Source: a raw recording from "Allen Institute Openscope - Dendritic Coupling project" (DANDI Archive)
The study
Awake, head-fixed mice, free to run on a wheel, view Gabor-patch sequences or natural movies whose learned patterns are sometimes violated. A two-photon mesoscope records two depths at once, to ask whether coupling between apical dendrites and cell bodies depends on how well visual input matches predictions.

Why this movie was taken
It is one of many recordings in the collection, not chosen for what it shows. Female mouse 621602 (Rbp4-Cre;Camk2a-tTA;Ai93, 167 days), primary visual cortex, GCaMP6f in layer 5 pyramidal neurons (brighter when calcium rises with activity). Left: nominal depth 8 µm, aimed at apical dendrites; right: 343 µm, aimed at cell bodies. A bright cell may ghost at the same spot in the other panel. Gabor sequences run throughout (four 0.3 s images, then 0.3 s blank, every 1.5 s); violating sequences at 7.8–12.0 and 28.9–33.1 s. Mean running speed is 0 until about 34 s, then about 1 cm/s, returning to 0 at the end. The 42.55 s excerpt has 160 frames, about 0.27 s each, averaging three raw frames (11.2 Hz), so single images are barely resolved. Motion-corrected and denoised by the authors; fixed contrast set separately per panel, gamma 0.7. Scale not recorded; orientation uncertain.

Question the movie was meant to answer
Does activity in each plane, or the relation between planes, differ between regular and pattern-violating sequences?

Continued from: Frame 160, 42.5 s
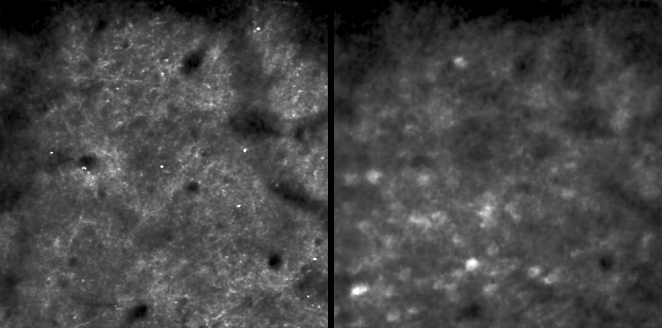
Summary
Layer 5 pyramidal neurons in visual cortex receive feedforward input mainly near the soma and feedback mainly in the apical tuft. GCaMP6f reports calcium entering either compartment during spikes or dendritic events. Here both compartments worked mostly sparsely. Tuft branches rose briefly around 0.5–1.3 s, with several somata active alongside. The initially brightest soma fell steeply by about 3 s and flared again at 38.5–38.8 s, whereas another stayed bright throughout. Somata then fired in scattered bursts that mostly cleared within one to two seconds, through the first violations (7.8–12.0 s) and the regular sequences after them. A lull at 25.7–27.6 s preceded the second violations (28.9–33.1 s), when three cells peaked together near 30.8–31.0 s and more joined from 32.6 s. Diffuse fluorescence in both planes climbed to its peak at 34.5 s, as slow running began, then fell to its lowest at 38.0 s. A marginal forked tuft dendrite lit at 11.2 and 23.3 s and most strongly at 39.6–39.9 s, collapsing by 40.4 s. Activity was sparse again at 42.5 s.

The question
Not answered. Both planes were active in regular and violating sequences, and no field-wide response began with either violation block. New somatic flares came at about 0.8 per second in the first violation block, 1.0–1.4 in the still regular stretches around and after it, and 2.8 in the second block. They stayed frequent, about 5 per second, in the regular sequences and slow running that followed, so a change of brain state explains the busy period at least as well as violation. The forked dendrite fired in both conditions. Some tuft and soma events overlapped (0.8, 12.0, 31.3–31.8, 35.3 s), yet no trunk links them, and some signals were leakage between planes (32.9, 39.6 s). With only two blocks and running confined to later regular sequences, neither a difference nor its absence can be established.

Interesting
1. The same marginal fork was active at 11.2 s (violating), 23.3 s (regular), weakly from 37.2 s and strongly, with more segments, at 39.6 s. One neuron's tuft may be recruited to different degrees: weak somatic bursts or input first, a regenerative dendritic spike last. I am confident of the repeat but not of the mechanism. In other V1 work branches of one layer 5 tuft are almost always active together [PMC6974354]. Faster imaging of one traced neuron, with local blockade of dendritic calcium channels, would test this.

2. Tuft segments beside a large vessel lit at 0.8 and 31.3–31.6 s, and a soma roughly beneath peaked one to two frames later both times. It tracked them better than any of about 60 other deep spots, and it also fired without them near 34.5 s. That fits one neuron whose somatic events do not all reach the tuft, but with two events and many candidates chance is plausible; my confidence is low. Trunk tracing and time-shuffled controls would separate these.

3. The diffuse rise began before measured running and then reversed during it. Arousal could recruit many fine processes; blood-vessel effects on fluorescence around locomotion [PMC12119086] could add, particularly to the later fall, when vessel interiors also darkened. Another mouse's recording without violations showed both planes brightening together as Gabors and running began. Pupil tracking and a calcium-insensitive reference would resolve it.

